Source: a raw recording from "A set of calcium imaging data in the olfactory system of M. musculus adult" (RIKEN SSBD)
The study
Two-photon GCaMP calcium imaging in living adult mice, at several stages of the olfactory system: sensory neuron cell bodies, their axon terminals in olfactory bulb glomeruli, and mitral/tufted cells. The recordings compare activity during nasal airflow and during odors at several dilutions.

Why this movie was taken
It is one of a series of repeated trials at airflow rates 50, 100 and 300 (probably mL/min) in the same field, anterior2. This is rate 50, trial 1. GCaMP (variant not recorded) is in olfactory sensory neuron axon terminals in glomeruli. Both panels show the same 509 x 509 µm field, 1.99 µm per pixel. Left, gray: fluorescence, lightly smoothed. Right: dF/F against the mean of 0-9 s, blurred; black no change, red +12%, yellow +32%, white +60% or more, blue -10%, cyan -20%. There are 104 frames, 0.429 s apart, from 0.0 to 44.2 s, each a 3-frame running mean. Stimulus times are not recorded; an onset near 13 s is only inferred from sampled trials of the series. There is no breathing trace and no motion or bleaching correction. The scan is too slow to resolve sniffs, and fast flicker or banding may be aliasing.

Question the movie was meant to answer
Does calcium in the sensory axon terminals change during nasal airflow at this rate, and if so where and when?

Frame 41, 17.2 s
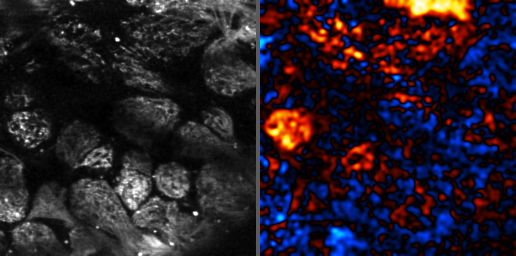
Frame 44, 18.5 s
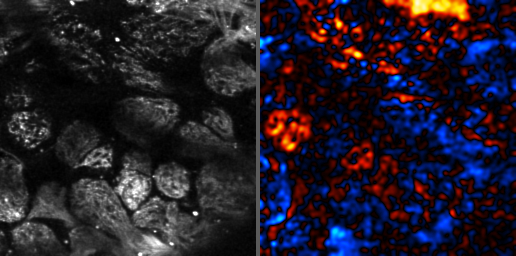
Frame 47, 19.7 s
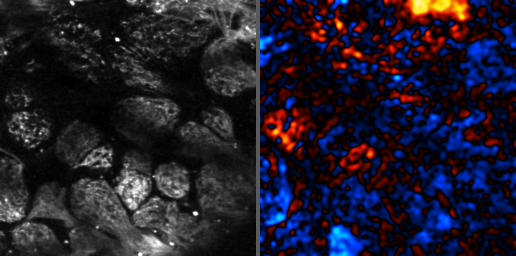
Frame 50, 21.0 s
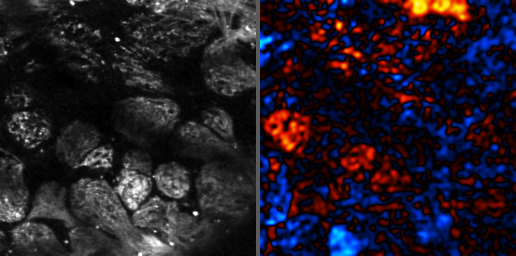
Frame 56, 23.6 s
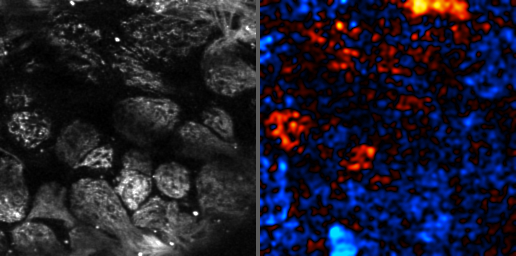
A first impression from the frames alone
One glomerulus loses calcium signal throughout probable airflow, then recovers and overshoots. Seen: a compact fall confined to one territory starts after 15.4 s, reaches about -15% at 23.6 s, eases from 24.9 s, returns to rest by about 28 s and becomes about +10% at 37 s. Its fine texture dims without rearranging. From earlier notes: it falls in all four trials at this rate and more at rate 300. Established: a fall in terminal GCaMP needs tonic calcium to lose. Inference: airflow reduces tonic firing of these receptor neurons, or lateral GABA-B/D2 inhibition lowers their terminal calcium, and release leaves a rebound. Its start 2-3 s after the fast responders suits slow inhibition or slow indicator decay.

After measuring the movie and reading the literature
Airflow lowers resting calcium in one glomerulus
While air probably flows through a mouse's nose, the nerve endings in one small unit of its smell centre dim by about a fifth to a half in all six recordings checked (one field of view) and recover when the flow probably stops; the cause is untested.

The cause could not be tested: there is no nasal recording, receptor block, calcium-insensitive label, zero-flow trial or stimulus log. What is seen is one glomerulus, in one field, dimming in 6 of 6 movies.

In the main movie its core loses 22% of its fluorescence by 20.6-23.6 s, about 13 baseline standard deviations, while four other glomeruli change by 2%. Elsewhere in tissue the worst patch is -10%. Texture only dims (correlation 0.97), the border is sharp and lateral shift is at most 0.15 pixel.

The other movies give 23, 23, 27, 35 and 46% at rates 50, 50, 100, 300 and 300. Detrended, all six lie between 18 and 44%. The fall starts 1-2 s after fast responders in five of six, and recovery begins near 24-25 s, when excited glomeruli shut off at rate 300.

Processing is an unlikely source. The view is a single optical plane, not a projection; the whole recording is used; and I measured the gray panel, not the dF/F panel. The three-frame mean blurs onsets by about 0.4 s and light smoothing blurs borders by a few pixels, but neither makes a 10 s local fall. An unsubtracted detector offset changes the percentages, not the sign.

Corrections to the first account: the overshoot is clear in 3 of 3 trials at rate 50 but in 0 of 3 at higher rates, and may be partly a slow baseline rise. A corner patch also falls in 6 of 6, and the late right-hand glomerulus dips 17% at rate 100.

A fall needs tonic calcium to lose; glomerulus-specific basal activity is reported (PMC13116878). I favour reduced tonic firing of the receptor neurons, at about 50%: at rate 50 the fall holds while visible excitation fades, and at rate 100 it is larger although the fast glomerulus responds less. Against this, depth across movies follows field excitation as well as rate (Pearson 0.94-0.97 and 0.92), so lateral presynaptic inhibition keeps 35%. The late start also suits it. Tissue just right of the border falls 4-8%, so axial motion or shading is unlikely but not excluded.

The nearest paper opened, PMC7335155, reports inhibitory responses to odours in mouse glomeruli. Left as new is a fall with airflow as the nominal stimulus. The probable source paper, Iwata 2017, could not be opened and may plot this field, so novelty against it is untested. The record does not say whether the air was odour-free. Filtered air, cell-body recording in the nose and bulbar receptor block would decide.

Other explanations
1. Lateral presynaptic GABA-B/D2 inhibition lowering terminal calcium, about 35%. For: late start; depth follows field excitation across movies (Pearson 0.94-0.97). Against: at rate 50 it outlasts visible excitation; the adjacent left glomerulus changes only -5.3 to +6.8%; order reversed between rates 50 and 100 for the fast glomerulus. Slow inhibition or glomeruli outside the field could answer these. It too needs tonic calcium.

2. Adaptation or depolarisation block after brief excitation, about 8%. For: a +1.4 to +4.9% bump at 13.7-14.6 s in five of six movies. Against: background shows a bump at least as large in four of six (0.3 to 5.8%), and the deepest trial has none.

3. Axial motion, focus, vessel shading or pH, about 7%. Against: sharp border, most neighbours flat, texture correlation 0.86-0.98. For: tissue just right of the border falls 4-8%, texture correlation is lowest (0.86) in the deepest trial, and there is no calcium-insensitive label.

4. Slow indicator decay as the cause of the late start: disfavoured. The fast glomerulus, same indicator, empties in about 2 s at offset. Decay near resting calcium was not measured.

5. Bleaching: excluded as the cause, since the signal recovers.

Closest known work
Nearest opened: PMC7335155 (passages; Zak 2020). It imaged mouse sensory axon terminals and somata and says inhibitory responses were more easily detected in glomeruli than in somata. Same: inhibitory responses in sensory terminals of mouse glomeruli. Differs: odour stimuli, constant 100 mL/min carrier air. What is left as new: the fall occurs with airflow as the nominal stimulus, in one glomerulus, and deepens with rate.

PMC8059884 (passages; Moran 2021): odour-evoked glutamate signal below baseline in glomeruli, possibly from receptor-level inhibition, adaptation or external tufted cells. Differs: odour, postsynaptic sensor.

Inagaki 2020, Cell Reports (not opened; title seen in the reference list of PMC11908152): widespread inhibition in sensory neurons in vivo. Probably the nearest phenomenon; contents known from memory only.

PMC13116878 (passages): tonic, glomerulus-specific basal calcium; nostril plugging lowers it. Same: tonic activity to lose. Differs: there, removing flow lowers activity.

PMC6597857 (passages): superficial tufted and mitral cells suppressed by clean-air inhalation. Differs: output cells.

PMC3578271 (passages): a glomerulus with decreased OGB-1 signal, and inhibited juxtaglomerular cells with rebound in 4 of 7. Differs: odour, mixed pre- and postsynaptic dye.

PMC5676773 (abstract only): odour-evoked inhibition of Drosophila sensory neurons through reduced constitutive receptor activity.

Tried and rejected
- Lateral motion: within-movie shift at most 0.15 px in the main movie and 0.45 px in any.
- General dimming or bleaching: four neighbours near flat, signal recovers.
- Saturation: none in the ROI.
- Baseline choice or drift: fall survives a later baseline and detrending, 18-44%.
- Noise: sham patch SD 1.1-1.8%, minimum -6.4%.
- Fixed post-inhibitory rebound: absent at rates 100 and 300.
- Slow indicator decay as the cause of delay: offset of the fast glomerulus is too quick.
- Uniqueness: rejected; a corner patch falls in 6 of 6.
- Separation of rate from field excitation across movies: failed, confounded.
- Openly readable source paper: not found.

